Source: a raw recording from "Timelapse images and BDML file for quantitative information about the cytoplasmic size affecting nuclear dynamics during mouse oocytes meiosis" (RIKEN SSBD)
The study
The authors followed live mouse oocytes with normal, experimentally halved or experimentally doubled cytoplasm through meiosis I by 3D confocal time-lapse, to test whether and how cytoplasm size matters for the acentrosomal spindle and chromosome alignment. Chromosomes were imaged together with the spindle, microtubule-organising centres (MTOCs) or kinetochores.

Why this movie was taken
It is one of several recordings of chromosomes and MTOCs in oocytes listed as having doubled cytoplasm; the collection allows comparison across cytoplasm sizes. Magenta: chromosomes (H2B-mCherry). Green: MTOCs (mNeonGreen-Cep192). The label names are inferred from companion recordings. There is one panel, a 53 µm field around the chromosomes, smaller than the cell, at 0.133 µm per pixel. There are 83 frames; the interval is not recorded (3 or 5 min elsewhere in the study, so about 4 to 7 h in total), nor is the time of nuclear envelope breakdown. Each frame is a maximum projection of 28 planes 1 µm apart, so depth is lost. The spindle is unlabelled and its orientation to the viewer is unknown. The stacks appear to have been top-hat filtered and registered, so cytoplasm and overall drift are not shown. Sudden dimming may be loss of focus.

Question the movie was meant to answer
How do the MTOCs and chromosomes change in number, shape and arrangement over time in an oocyte with doubled cytoplasm?

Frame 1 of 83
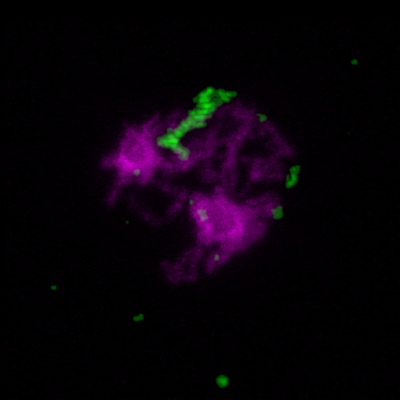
A mouse oocyte has no centrioles, so it must build its meiosis I spindle from many acentriolar MTOCs, clusters of pericentriolar material in which Cep192 helps recruit microtubule-nucleating factors. In other work, MTOCs are stretched and fragmented around nuclear envelope breakdown, then gathered among microtubules and sorted to two poles while the bivalents condense and align. This experiment asks whether doubled cytoplasm, which may bring extra MTOC material and a larger volume to search, changes that sequence.

The oocyte appears to be in late prophase, at or just before envelope breakdown. Its H2B-labelled chromatin is still uncondensed, a meshwork of strands filling a roughly rounded territory about 25 µm across, close to germinal vesicle size, with no discrete bivalents. Two dense chromatin masses are probably heterochromatin clustered around nucleoli, though neither nucleoli nor the envelope is labelled.

Most Cep192 sits in one lumpy, bent ribbon over 10 µm long, apparently lying along the nuclear surface. Its shape suggests a large MTOC already being stretched, in other oocytes by dynein pulling after PLK1 loosens it. Smaller MTOCs hug the nuclear rim, and a few lie out in the cytoplasm. Those overlying chromatin are probably on the nuclear surface above or below it, since depth is collapsed.

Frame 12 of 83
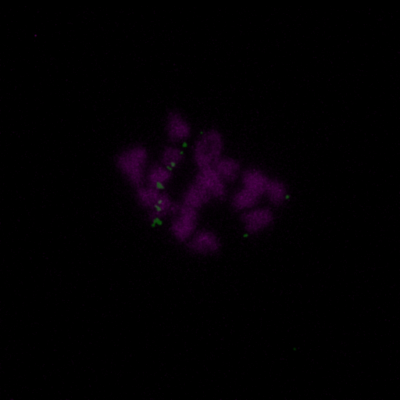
The oocyte has most likely passed through envelope breakdown and entered early prometaphase. H2B-labelled chromatin first condenses and draws in, shrinking from about 25 to 17 µm across by frame 5 as its meshwork resolves into thick lumps. The condensing bivalents probably lose their attachment to the envelope as it fails. They then stay clustered until about frame 9 before spreading into separate bodies about 23 µm across, perhaps pushed outward by microtubules growing among them.

The main MTOC is remodelled alongside. Its ribbon balls up or turns end-on at frame 2, then draws out across the chromatin to about 15 µm by frame 5, as expected once PLK1 has loosened MTOCs and dynein stretches them [PMC4501430]. From frame 6 both labels fade together, H2B to about a third and Cep192 further still, and sibling oocytes in the same series fade over similar frames, so this is an imaging fault rather than biology. The row of small foci left at frame 12 keeps the ribbon's course and may be only its brightest points, so neither fragmentation nor Cep192 loss can be inferred. No poles have formed.

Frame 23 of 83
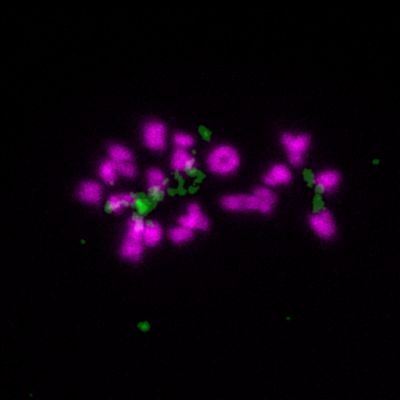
The oocyte is now in prometaphase, individualising its bivalents and dispersing them while MTOC material collects at two separate sites. The chromosomes spread mainly along one axis, from about 23 to 32 µm by frame 16 and 35 µm by frame 23. Compact bivalents become distinct, including a ring with an open centre, probably held by chiasmata on both arms. A larger ring of chromatin seen at frames 16-19 breaks into several bivalents by frame 21, perhaps freed from a nucleolar remnant.

As the signal recovers, the main Cep192 body is again a continuous band with a short trail by frames 14-16, so much of the original ribbon had probably stayed whole. It then bends into a dense focus with a looser trail, and bivalents lie around it. About 23 µm away, small MTOCs beside outlying bivalents approach and form a short chain between them. Clustering by microtubule motors and unlabelled asters pushing chromosome arms could explain both changes, but these unequal sites are not yet poles: no plate lies between them. A cytoplasmic MTOC remains apart.

Both labels brighten together, so Cep192 recruitment cannot be inferred.

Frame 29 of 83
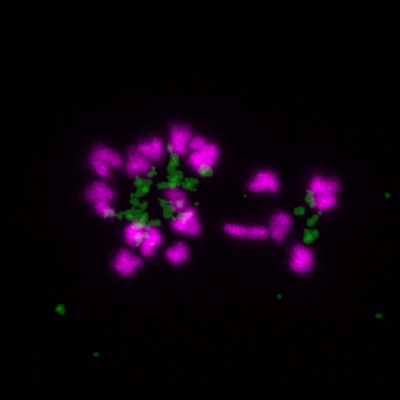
The oocyte is reshaping its larger MTOC domain rather than tightening it into a pole. The dense Cep192 focus loosens by about frame 27 into a branched network of small foci, while H2B brightness holds, so this is unlikely to be dimming. In other oocytes KIF11 drives such fragmentation after envelope breakdown, and it is a likely cause here.

Bivalents increasingly encircle this network, forming a ring about 18-20 µm across with one body overlying its middle. This fits a ball of microtubules pushing chromosome arms to its surface, though projection could exaggerate the ring. The open-ringed bivalent joins its edge after a separate MTOC comes alongside, and its hole closes, probably as it rotates.

The smaller MTOC chain also separates into pieces among outlying bivalents. A rod-shaped bivalent lies between the sites, perhaps under tension or simply turned edge-on. Chromosomes still span about 34 µm, so the two domains have not merged into one bipolar array, and a cytoplasmic MTOC remains uncaptured.

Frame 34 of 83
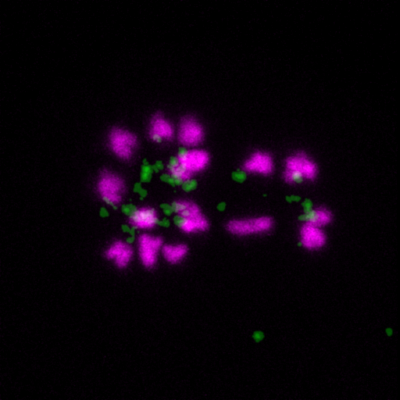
The oocyte is starting to bridge its two MTOC domains. The larger Cep192 network breaks further into separate foci, and two of them move out on the side facing the smaller domain. The bigger one sits at the network's edge from about frame 30. By frame 34 it is about 6 µm clear and beside a bivalent in the gap; a smaller focus follows. KIF11 sliding antiparallel microtubules apart, or transport toward chromosomes, could drive this.

Bivalents space out around the foci. Together with those in the gap, they now outline one elongated cavity with MTOCs inside, perhaps a single microtubule mass carrying chromosomes on its surface. The rod-shaped bivalent stays about 6 µm long and nearly parallel to the line between domains, which favours sustained tension, though a stable edge-on view remains possible. Its neighbour leaves it for the smaller MTOC chain. The chromosome span shortens only slightly, to about 32 µm. There are still no compact poles or plate, and cytoplasmic MTOCs remain outside.

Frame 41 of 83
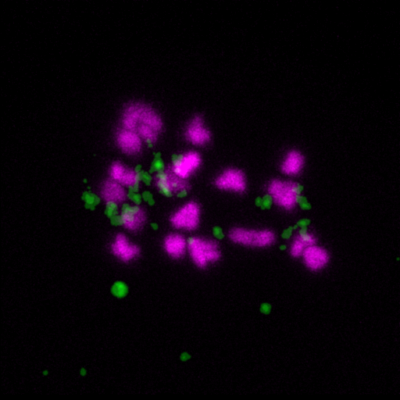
The oocyte is moving MTOCs from its larger domain toward the smaller one. The leading Cep192 focus passes along the gap bivalent, clears it by frame 39 and reaches a bivalent of the smaller domain; the smaller follower catches up and pairs with it by frame 41. A third focus leaves the larger network at frame 40 and stops at one end of the rod-shaped bivalent. KIF11 sliding or minus-end transport toward the smaller aster could drive this.

Other foci lie beyond the chromosomes on the opposite, outer side of the larger domain, perhaps early outward sorting into a second pole. The rod stays about 6 µm long with MTOCs now near both ends. That arrangement would allow bipolar tension, but its length does not change when the second MTOC arrives and kinetochores are unlabelled. Elsewhere the bivalents regroup and the cavity outline blurs; their span stays near 33 µm, without a plate.

Cytoplasmic MTOCs gain visible members, some perhaps arriving from other depths. One moves about 5 µm closer to the chromosomes, possibly carried by dynein, but none has joined.

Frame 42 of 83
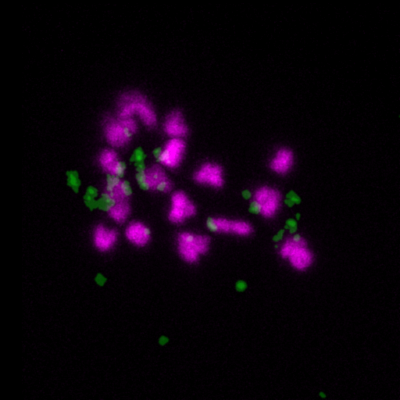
The oocyte keeps its two-domain layout, but its chromosomes and MTOCs are being rearranged locally. On the outer side of the larger domain, bivalents move inward by up to about 3 µm relative to their neighbours, leaving three Cep192 foci largely outside them. At the smaller domain, an outer focus also clears its bivalent. This modestly strengthens the case for outward sorting of MTOCs, probably by KIF11, although one interval cannot show that it will last.

Between the domains, the third focus advances about 1.5 µm and now overlaps the near end of the rod-shaped bivalent, while the gap to the MTOCs at its far end widens to about 3 µm. The rod stays about 6 µm long with a slightly narrower middle, consistent with stretching, but bipolar attachment remains unproven. The paired foci separate, one now overlapping a bivalent. A neighbouring bivalent moves about 2.5 µm back toward the larger domain, meeting a small focus. The chromosome span remains about 33 µm, with no plate.

The brightest cytoplasmic MTOC loses most of its signal while another keeps its own, so it has probably moved in depth.

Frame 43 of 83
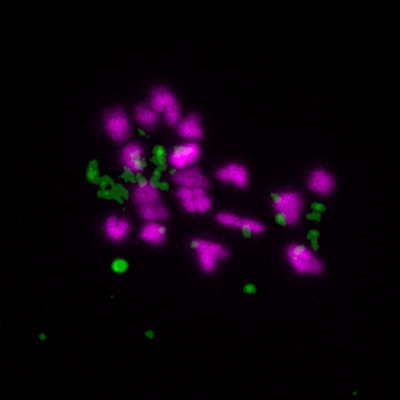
The oocyte continues transferring MTOC material toward its smaller domain, and the clearest sign is along the rod-shaped bivalent. The focus at the rod's near end now lies more than halfway toward its far end, an advance of about 3 µm along it, assuming it is the same focus. The rod tilts and lengthens from about 6 to 7 µm. Microtubules may be stretching it, although an MTOC moving past is not a fixed anchor. Minus-end-directed transport or KIF11 sliding remains plausible.

In the larger domain, the outer foci link into a branched band, and nearby bivalents move about 1-2 µm further off the MTOCs, extending the outward sorting. At the smaller domain, an isolated bivalent swings about 4 µm to within about 3 µm of the outer MTOCs, perhaps captured by their microtubules. Chromosomes span about 35 µm, without a plate. The cytoplasmic MTOC that had faded at frame 42 returns to its earlier brightness and size, so a depth change explains it better than fusion. A second one continues to close on the smaller domain's chromosomes, now about 5 µm away.

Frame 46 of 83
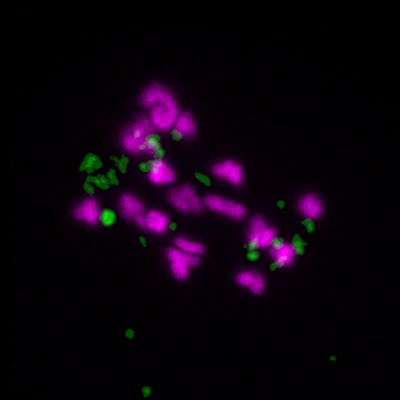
The oocyte completes one MTOC transfer and brings two cytoplasmic MTOCs to its chromosomes. The focus travelling along the rod-shaped bivalent reaches its far end at frame 44, leaves it at frame 45 and enters the smaller domain, now a tighter cluster. Another Cep192 focus appears between the domains, probably from the larger one, so transport may be continuing. The rod shortens from about 7 to 6 µm and thickens as the MTOC departs, suggesting that passing microtubules had stretched it, although rotation could contribute.

The bright cytoplasmic MTOC comes into contact with a bivalent by frame 45; dynein-driven capture is likely. The second, which has been approaching over many frames, reaches the chromosomes at frame 45 and sits among the smaller domain's MTOCs at frame 46, so this one is very probably captured too. Meanwhile, an outer bivalent moves about 4 µm to touch the larger domain's outer foci, so outward sorting is not steadily clearing chromosomes from that side. Overlapping bivalents separate beside the smaller domain. Chromosomes span about 33 µm, without compact poles or a plate.

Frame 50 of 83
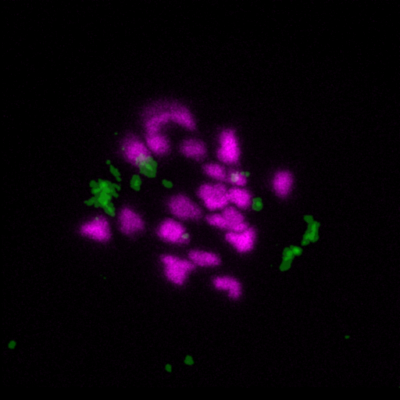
The oocyte is becoming bipolar: its MTOCs sort into two opposed poles and its bivalents gather between them. The change is clearest at the smaller domain, where scattered Cep192 foci coalesce and, at frames 49-50, clear the chromosomes. The bivalent they overlapped moves about 4 µm inward, leaving a gap of about 5 µm. Kinetochore capture and polar ejection by chromokinesins could drive this congression, while KIF11 probably pushes the MTOCs outward.

The larger domain's outer foci also tighten. The bright cytoplasmic MTOC most likely joins them at frame 48, so its contact with a bivalent was a stop on the way. The focus seen between the domains appears to travel about 6 µm past the central bivalents toward the smaller pole, suggesting continued transfer.

The poles stay about 27 µm apart while the chromosome span shrinks from 33 to 29 µm. Several bivalents lie in a column across the axis, but with others still lagging near the larger pole this is not yet a plate. Outward sorting, doubted at frame 46, now looks sustained.

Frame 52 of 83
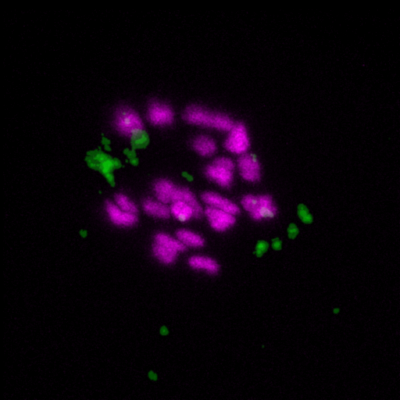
The oocyte is keeping two poles about 26 µm apart while stragglers from both ends move inward, so congression has become two-sided. The two bivalents lagging beside the larger pole shift about 3 µm or more toward the centre by frame 52, and the bivalent isolated on the smaller-pole side rejoins the others. The chromosome span falls from about 29 to 25 µm. Kinetochore capture plus chromokinesin pushing is the likely cause.

A hooked chromatin mass straightens and separates into a compact bivalent and a 7 µm bar nearly parallel to the pole axis, suggesting bipolar stretching, though rotation could contribute.

The poles mature unequally. The larger Cep192 mass tightens, whereas the smaller resolves into four foci along a 7 µm arc, so its coalescence at frame 50 has not held. An interior focus moves about 2.5 µm away from the larger pole, though two intervals do not show that it is crossing. The column seen at frame 50 has opened, with one bivalent displaced toward the smaller pole alongside an MTOC.

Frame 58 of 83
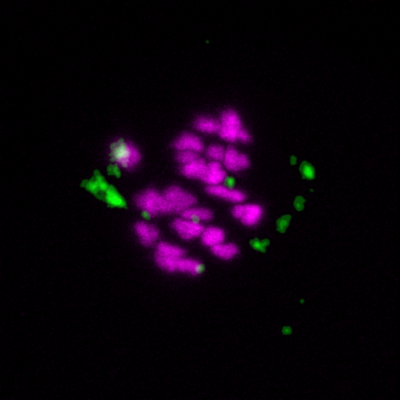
The oocyte is gathering all but one of its bivalents into a broad band between the poles, which stay about 25 µm apart. One straggler beside the larger pole travels about 5 µm inward by frame 55 and joins the others; excluding the remaining laggard, chromosome spread along the pole axis falls from about 23 to 17 µm. Many bivalents now lie side by side as short rods roughly along that axis, consistent with tension from opposite poles, but their staggered positions show there is no tight plate. The laggard stays beside a Cep192 cluster at the larger pole, perhaps attached to only that pole.

The larger pole packs into a dense band. The smaller widens into a 12 µm arc, gaining at least one MTOC that emerges from among the bivalents. KIF11 sorting without strong pole focusing could produce this broad end, as in other mouse oocyte spindles.

An interior focus that had been moving away from the larger pole turns back and ends beside it, so MTOCs among the bivalents do not all travel the same way.

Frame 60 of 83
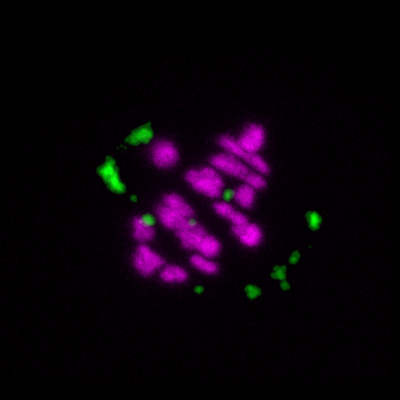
The oocyte's spindle is turning as one unit: both poles and the chromosome band rotate together by roughly 20-25° while the poles stay about 25 µm apart. Rod-shaped bivalents follow the changing pole axis and remain nearly parallel to it, strengthening the case for microtubule coupling to both poles. The force turning the spindle is unseen.

The remaining laggard separates from its Cep192 cluster and its gap to the band narrows from about 4 to 2 µm, so it is probably beginning congression. The persistent attachment suggested at frame 58 looks less likely, although rotation could alter apparent overlap. Excluding it, the band remains about 15 µm deep.

The larger pole opens into two dense masses joined by tiny foci, so its packing has not held. An MTOC clears a bivalent on the smaller-pole side, while another, first seen at frame 59, moves about 4 µm toward the larger pole. Outward sorting thus continues in both directions. A cytoplasmic MTOC disappears as a focus joins the smaller arc; capture is possible, but identity is uncertain.

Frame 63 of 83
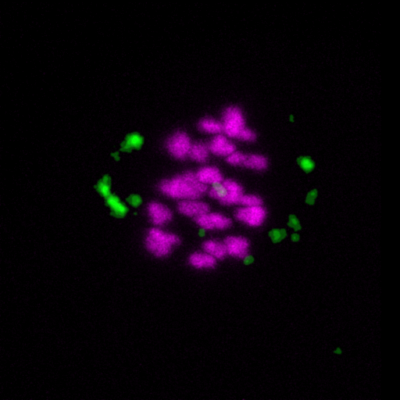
The oocyte's spindle swings back as one unit, undoing most of the turn it had just made, while its last clear laggard joins the chromosome band. The pole axis reverses by about 20-25°, mostly in the final interval, and the rod-shaped bivalents swing back with it at a pole separation of about 24 µm, consistent with shared microtubule coupling. A reversal this quick suggests a spindle rocking under opposing pulls, or one that is not firmly anchored, rather than steady rotation. The laggard moves from about 4 to 6 µm from its Cep192 mass and touches neighbouring bivalents, strengthening the case for congression. The band is still about 15 µm deep, so congression has not produced a tight plate.

MTOC sorting continues at both ends. A focus leaves a bivalent, closes a gap of about 4 µm and reaches the larger pole by frame 62; another shifts along the outermost bivalents toward the smaller pole. KIF11 sliding or minus-end-directed transport could drive both. Two foci remain among the bivalents, so sorting is incomplete.

A cytoplasmic MTOC visible again from frame 61 makes the capture suggested at frame 60 doubtful; a depth change could explain its disappearance.

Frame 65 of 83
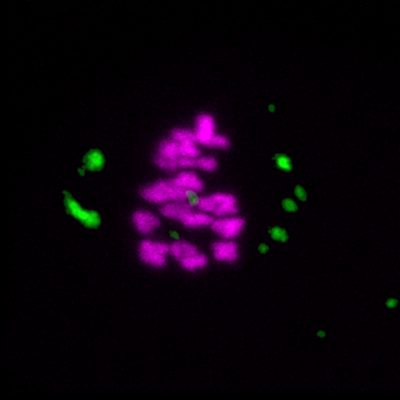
The oocyte's spindle is lengthening while its chromosome band stays nearly as deep, and most of this happens by frame 65. The poles move from about 24 to 26 µm apart, both withdraw from the bivalents, leaving gaps of roughly 3-7 µm, and the band thins by only about 1 µm, to 14 µm. KIF11 sliding antiparallel microtubules probably drives the poles outward, while kinetochore pulling and chromokinesins hold the bivalents near the middle. Tilting into the imaging plane could also add apparent length. The pole axis swings back by only about 7-9° more, so the fast rotation has eased.

MTOC material consolidates at both poles. The focus delivered to the larger pole merges into its elongated Cep192 band by frame 65, although the pole still has two masses. On the other side, an MTOC leaves the outermost bivalent and clears it by about 2 µm, joining the smaller pole's arc; two neighbouring foci there probably fuse. Two interior foci remain unsorted. One lower-edge bivalent separates from its neighbour, but the others stay together, so this is not anaphase.

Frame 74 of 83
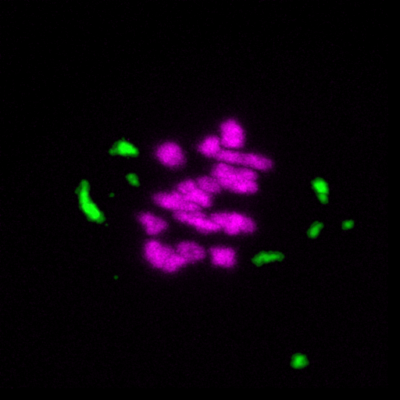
The oocyte is clearing the last visible MTOCs from among its bivalents while another approaches from the cytoplasm. One interior Cep192 focus crosses toward the larger pole, reaches the band's edge by frame 69, follows a bivalent's tip and clears it by frame 73. The second exits on the same side around frame 68, then probably merges or fades. KIF11 sliding or minus-end-directed transport could drive this outward sorting. At the smaller pole, neighbouring foci probably fuse into a stretched MTOC, though the pole stays a broad arc. After frame 69 a cytoplasmic MTOC closes most of its gap, to about 4 µm, probably pulled in by dynein, but it has not joined.

The poles reach about 28 µm apart, and several bivalents form long, thin rods, consistent with stronger bipolar tension. A rounded bivalent instead leaves the band by frame 70 and stops about 2 µm from the larger pole's upper mass, perhaps after losing balanced attachment. From its place it may be the same bivalent that lagged until frame 63, though crowding breaks the track. The band stays about 14 µm deep even with the spindle near its full projected length, so this looseness is not simply tilt.

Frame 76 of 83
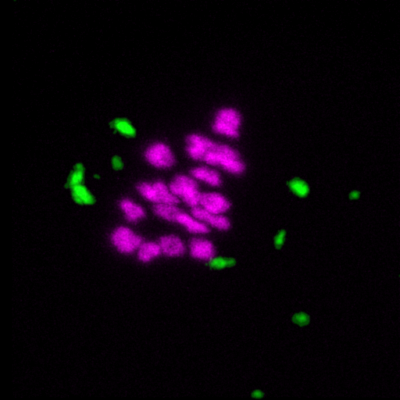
The oocyte's spindle appears to be turning again and tilting out of the imaging plane, rather than starting anaphase. The pole axis and the rod-shaped bivalents swing together by roughly 10-15°, while pole separation falls from about 28 to 24 µm. The chromosome band narrows by about 1 µm, to 13-14 µm, and several rods look shorter. Tilt explains this joint foreshortening better than tighter alignment, although real spindle shortening remains possible. Bivalents look better separated, but no homologue sets move apart.

The smaller pole is still unstable. Its two touching upper foci become one compact MTOC, probably by fusion, whereas its lower, elongated MTOC closes a 2 µm gap and touches the band's edge bivalent, so that end remains poorly focused. The rounded bivalent keeps its place beside the larger pole.

Cytoplasmic MTOCs vanish at frame 75, and others or the same ones are visible at frame 76, probably through depth changes. The nearest is about 7 µm from the pole, so no capture can be claimed.

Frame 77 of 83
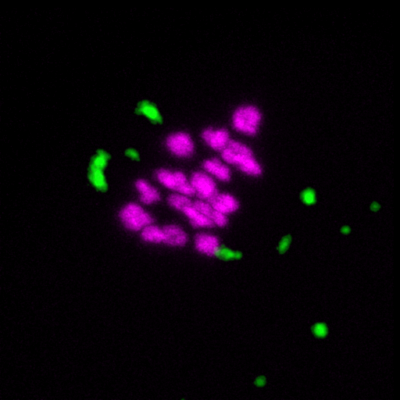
The oocyte's spindle keeps turning as a unit. The pole axis and the rod-shaped bivalents swing together by another 5-10°, as expected if microtubules couple the chromosomes to both poles. Pole separation is still edging down, by about 1 µm to 23 µm, while the band stays near 13-14 µm deep, so the foreshortening has slowed rather than stopped. Bivalents overlap in some places and separate in others, but homologues do not part, so anaphase has not begun.

MTOC material gathers a little more at the larger pole's side mass: its two touching Cep192 foci join into a continuous curved band about 6 µm long, though two cores remain, so fusion is probably incomplete. The pole's upper mass stays separate, about 10 µm away. The smaller pole is still a loose arc about 13 µm across, and its lowest MTOC still touches the edge bivalent. The rounded bivalent stays off the band near the larger pole. A cytoplasmic MTOC becomes visible about 7 µm from the smaller pole, perhaps from another depth; none is visibly captured.

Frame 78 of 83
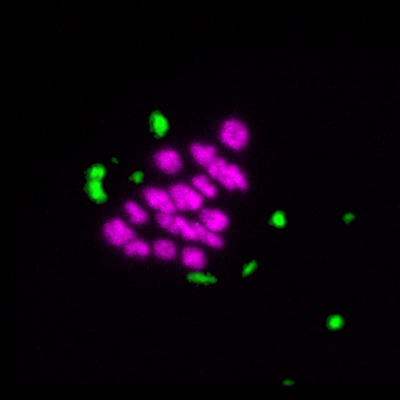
The oocyte's poles draw in toward the chromosomes on both sides, a change that tilt alone explains less well than at frame 76. Projected pole separation falls from about 23 to 20-21 µm, with Cep192 foci at each end shifting some 1.5-3 µm relative to the bivalents. The chromosome band stays about 14 µm deep and only some rods look shorter. Real spindle shortening is therefore plausible, perhaps from weakened outward sliding, although the poles may tilt differently from the band.

The pole axis swings another 8° or so, but the long chromosome column barely turns and rods turn unevenly, so the poles and band are briefly out of step. The larger pole also opens, its two masses moving about 1 µm further apart, as expected if a broad, ring-like pole is turning toward the viewer.

The smaller pole's lowest MTOC slides past the edge bivalent and narrowly clears it, yet that arc remains about 13 µm wide. Two lower bivalents separate without homologues visibly parting, so anaphase has not started. The brightest cytoplasmic MTOC lags behind the spindle's movement, suggesting it is uncoupled.

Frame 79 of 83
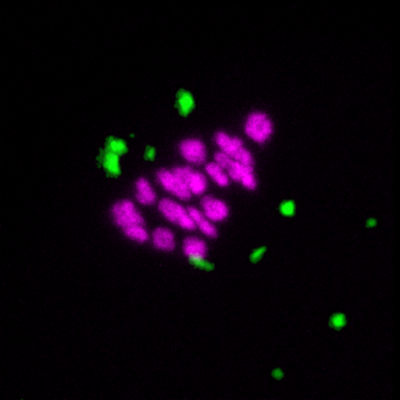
The oocyte's spindle resumes turning as a unit and barely shortens in this interval. The pole axis and the long chromosome column both swing about 7° in the same direction, and several rod-shaped bivalents follow, so microtubules probably still couple chromosomes to both poles. Frame 78's mismatch may therefore have come from differential tilt or brief local rearrangement. Pole separation holds near 20 µm, but one interval cannot tell an end to shortening from a pause.

The rounded bivalent gains about 1 µm from the larger pole's upper mass and shifts slightly toward the band, now nearer 13 than 14 µm deep. Renewed pulling from the opposite pole could explain this, but the step is small. Other bivalents slide side by side or overlap without homologues parting, so anaphase has not begun.

The smaller pole's lowest MTOC overlaps the edge bivalent again, so its clearance at frame 78 has not lasted. One cytoplasmic MTOC drifts about 2 µm farther from this pole while the brightest barely follows the turn, strengthening the case that both are uncoupled.

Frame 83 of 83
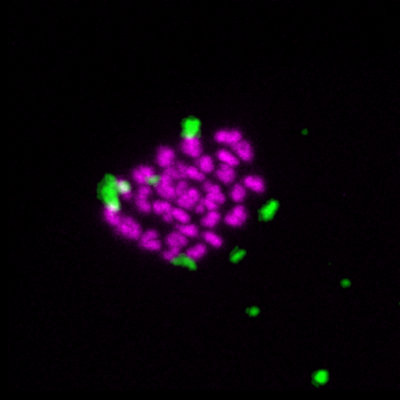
The oocyte enters anaphase I between frames 82 and 83: its bivalents split almost synchronously into separate homologues. At frame 82, roughly 20 large H2B-labelled bodies remain; one frame later there are more than 30 smaller ones, a jump that tilt alone cannot explain. APC/C activation most likely released separase to cleave arm cohesin and free the chiasmata. Homologues still intermingle, so two sets have not parted, although the chromosome zone widens by about 2 µm along the pole axis. A tilted spindle could hide further separation.

Beforehand, projected pole separation falls from about 20 to 16 µm by frame 82, then changes little. The larger pole's two masses spread to about 13 µm apart, and after frame 80 the pole axis swings back by 15-20°. In the electrofusion control of this collection, poles also close from about 24 to 15 µm and open into rings as a compact plate turns toward the viewer before anaphase, so tilt is the likelier explanation here than contraction. Larger-pole MTOCs now contact or overlap chromosomes in projection, while the smaller pole remains an open arc and cytoplasmic MTOCs stay outside. Division begins without a tight plate having been seen. Mouse oocytes in general respond weakly to a few misaligned bivalents [PMC3898714], so this need not reflect doubled cytoplasm, and checkpoint activity is unseen here.

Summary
A mouse oocyte without centrioles sorts many MTOCs into two poles while microtubules, unseen here, position its bivalents. The frame interval is unknown, but the movie probably covers 4-7 h. At frame 1, chromatin is uncondensed and most Cep192 lies in one ribbon over 10 µm long along the probable nuclear surface. Chromatin condenses by frame 5, and the envelope has probably broken down by frame 12; the signal fades between about frames 6 and 18 for imaging reasons, so MTOC break-up cannot be judged then. Bivalents disperse over about 35 µm, and MTOC material forms two unequal domains about 23 µm apart by frame 23. The larger domain loosens into many foci (27-34), some of which cross to the smaller one (34-50), probably by KIF11 sliding or minus-end transport. Two cytoplasmic MTOCs probably join as well (46 and 48). Bipolarity emerges around frames 49-50. Bivalents gather into a band by frame 58, but it stays about 13-15 µm deep from frame 61 while interior MTOCs are cleared, mostly by frame 74. Meanwhile the whole spindle swings back and forth: about 20° one way (58-60), about 30° back (60-65), the first way again (74-80) and partly back before anaphase. Projected pole separation falls from 28 to 16 µm (74-82), probably in large part by tilt, and homologues split at frame 83.

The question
The movie answers this partly. MTOCs go from one ribbon plus several small pieces (frame 1) to roughly twenty or more foci in two domains (41), then to fewer, larger bodies at two poles (74). The larger pole consolidates into two dense masses, 7-9 µm apart at frames 60-74 and 13 µm apart by the end, while the smaller stays a loose arc, so neither is focused to a point. Chromosomes go from a meshwork (1) to scattered bivalents (23-41), a broad band of axial rods (58-74) and separated homologues (83). Exact numbers are unreliable because projection, overlap and focus changes hide or merge bodies. One doubled oocyte cannot show that cytoplasm size caused any of this, and the missing interval prevents absolute rates.

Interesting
1. The two early MTOC domains appear to seed the two poles, and their inequality persists (frames 23, 52, 74). Another doubled oocyte in the collection also passes through two MTOC domains ringed by bivalents, so the layout recurs. Starting MTOC distribution may therefore set pole asymmetry. Confidence is moderate; photoconverting Cep192 in the ribbon would trace its contribution to each pole.

2. Some cytoplasmic MTOCs remain outside the spindle at anaphase onset (frame 83), although two probably joined, one at each domain (frames 46 and 48). Doubled volume may put some beyond capture range, but the electrofusion control also keeps a few outside its spindle late in meiosis I, so this may be normal. Persistence is fairly certain; the cause is speculative. Whole-cell 3D counts across halved, normal and doubled oocytes, with and without dynein inhibition, could test it.

3. Homologues separate without a tight plate having been seen (frames 74-83). The band is 13-15 µm deep even when the poles lie 26-28 µm apart, whereas side-on plates reach 8-10 µm in the control and in another doubled oocyte, so loose alignment is probably real in this cell but not shared by every doubled oocyte. The late pole shortening is weaker evidence, because the control shows the same foreshortening as its spindle tilts. Mouse oocytes generally tolerate a few misaligned bivalents [PMC3898714], so a size effect on the checkpoint is unproven. Original stacks would resolve tilt, while Mad2 and securin reporters with labelled microtubules and kinetochores would test checkpoint state and attachment.

